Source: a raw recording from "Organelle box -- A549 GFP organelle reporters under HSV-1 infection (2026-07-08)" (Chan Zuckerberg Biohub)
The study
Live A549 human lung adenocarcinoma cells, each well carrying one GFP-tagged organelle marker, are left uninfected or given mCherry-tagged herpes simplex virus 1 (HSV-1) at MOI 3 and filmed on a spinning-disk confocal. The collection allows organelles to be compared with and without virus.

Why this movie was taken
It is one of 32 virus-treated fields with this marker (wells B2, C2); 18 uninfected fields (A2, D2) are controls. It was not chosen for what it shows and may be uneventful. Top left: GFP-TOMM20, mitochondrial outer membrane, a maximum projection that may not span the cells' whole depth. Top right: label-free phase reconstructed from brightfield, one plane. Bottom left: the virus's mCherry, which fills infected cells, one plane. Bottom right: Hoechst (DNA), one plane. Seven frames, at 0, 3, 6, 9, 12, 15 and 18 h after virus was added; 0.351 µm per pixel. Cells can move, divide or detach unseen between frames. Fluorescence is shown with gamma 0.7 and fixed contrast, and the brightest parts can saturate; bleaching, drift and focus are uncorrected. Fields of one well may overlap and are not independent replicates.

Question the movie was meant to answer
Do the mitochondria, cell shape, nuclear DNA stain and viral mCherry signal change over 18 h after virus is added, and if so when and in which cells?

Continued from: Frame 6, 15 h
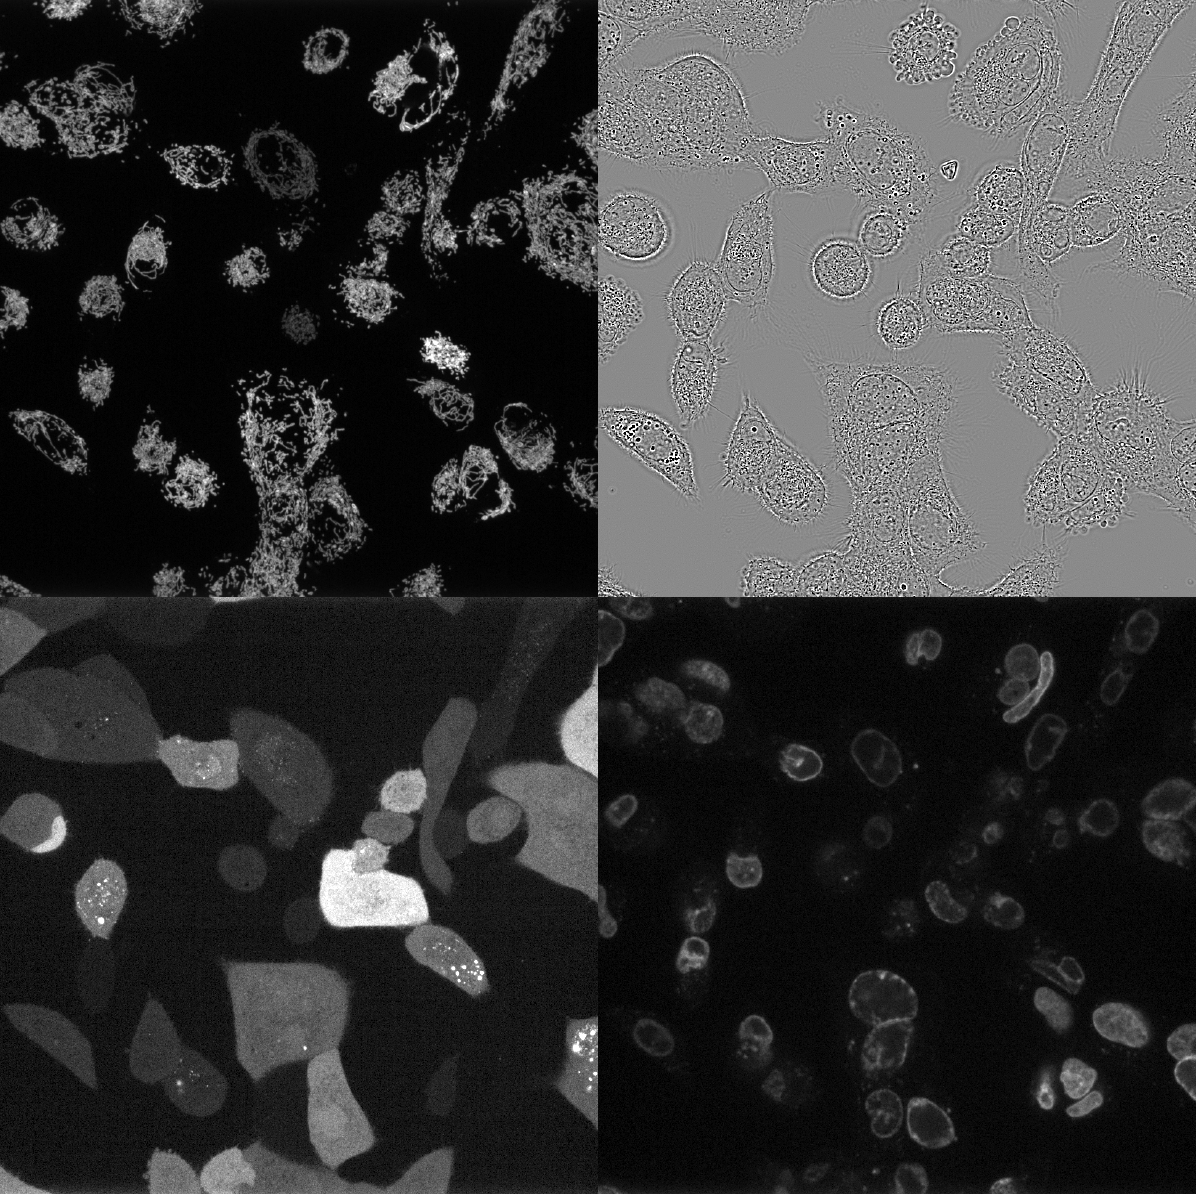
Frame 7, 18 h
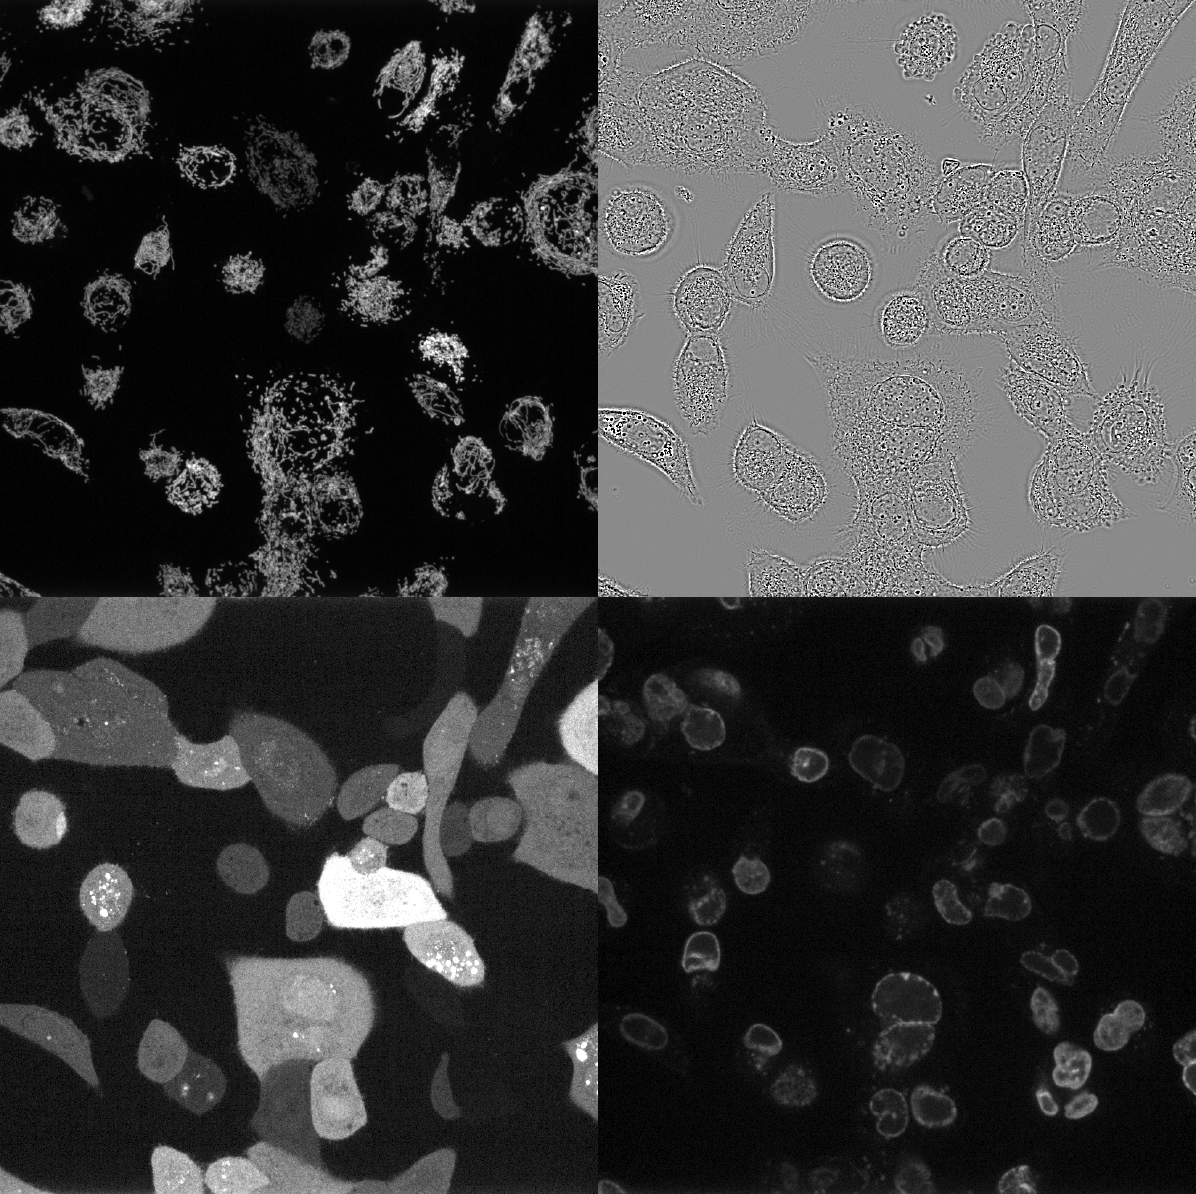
HSV-1 expression keeps rising at 18 h in cells that were already positive, without visible wholesale cell loss. In the central pair, the reporter is now brighter over both nuclei than in the surrounding cytoplasm. Nuclear accumulation is likely, although cell thickness could contribute. Their DNA remains at the rim, with bright clumps in both nuclei, consistent with continued displacement of chromatin by replication compartments.

Mitochondria around the upper central nucleus are short and scattered while the body has widened to about 1,700 µm², strengthening the 15 h reading. The right-edge and large upper-left cells instead gather theirs into perinuclear rings. Other work finds perinuclear but elongated mitochondria in HSV-1 infection (PMC11045090) or fragmented ones in monocytic cells (PMC8609356). Uninfected fields also contain rings at 18 h, so rings are not specific.

Puncta have enlarged in the oval left-hand cell, beside the brightest cell and in the upper-right spindle cell, suggesting progressive accumulation. One of the two abutting round cells is gone from its place; an additional mCherry-positive cell has joined the upper-right group, so it may have moved there or detached. The blebbed cell and several lower-right cells still lack clear mCherry, so neither blebbing nor mitochondrial shape alone identifies infection.

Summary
HSV-1 uses the host nucleus to express and copy its genome, and this A549 sheet passed through that program unevenly. From 0 to 3 h no mCherry was visible, while mitochondria lengthened in many spreading cells and a probable division finished; uninfected cells spread similarly. At 6 h two cells became barely mCherry-positive, and others retracted. By 9 h expression was clear in a subset, and several positive nuclei had DNA at the rim around a dim interior, probably because replication compartments displaced chromatin. The sheet pulled back from about 88% cover at 6 h to 70% at 12 h. The central two-nucleus unit contracted at 9 h with mCherry barely above background; its mitochondria reopened by 12 h around enlarged nuclei without a wider footprint, and it respread only at 15 to 18 h. mCherry reached roughly half of the cells at 12 h and most by 15 h, rim-bound DNA became common, and gaps persisted. Mitochondria became short and scattered in the central unit, ring-like in some other cells, and stayed filamentous in a few. Bright mCherry puncta grew in several cells. Most cells remained attached, some rounded.

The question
Largely answered. All four features change. mCherry is marginal at 6 h, clear at 9 h, and present in most cells by 15 to 18 h. Nuclear DNA shifts to the rim from 9 h, mainly in mCherry-positive cells but sometimes while the reporter is still weak; three uninfected fields show no comparable hollowing, so this is the most convincing infection-linked change. Typical nuclear Hoechst falls to about a third of its starting value in three virus-treated fields but only to about 50 to 65% in the uninfected ones; dimming alone is therefore not specific, and focus and rounding contribute. Retraction begins by 6 h, partly in cells without visible mCherry. All three virus-treated fields lose cover after 3 h, while the uninfected fields close to 95% or more and show later divisions, so retraction is linked to virus treatment. Mitochondria change differently between cells, and rings also occur without virus; late shortening in the respreading central unit (15 to 18 h) is suggestive. Three-hour gaps limit ordering, and few wells were compared.

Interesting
1. The central "pair" may be one binucleate cell: both nuclei lie within one contracted body at 9 h and one mCherry outline from 12 h, and both remodel by 12 h. Shared cytoplasm could synchronise infection. Moderately sure; a membrane dye and volumetric imaging would test it, with ICP8 staining to compare replication compartments.

2. At the left edge, a bright mCherry cell, one of the two 6 h starters, shares a straight border with a dimmer neighbour at 12 h inside one rounded outline. It is a crescent at 15 h and smaller still at 18 h, while the neighbour brightens. Engulfment or fusion with mixing of contents is possible, but overlap plus new expression could look the same. Low confidence; frequent volumetric imaging of mixed cells with two cytoplasmic labels would test it.

3. Growing mCherry puncta could be lysosomes or autophagosomes holding acid-resistant mCherry, or aggregates. Accumulation is fairly certain, identity is not. LAMP1 and LC3 staining, bafilomycin, and an acid-sensitive reporter would separate these.

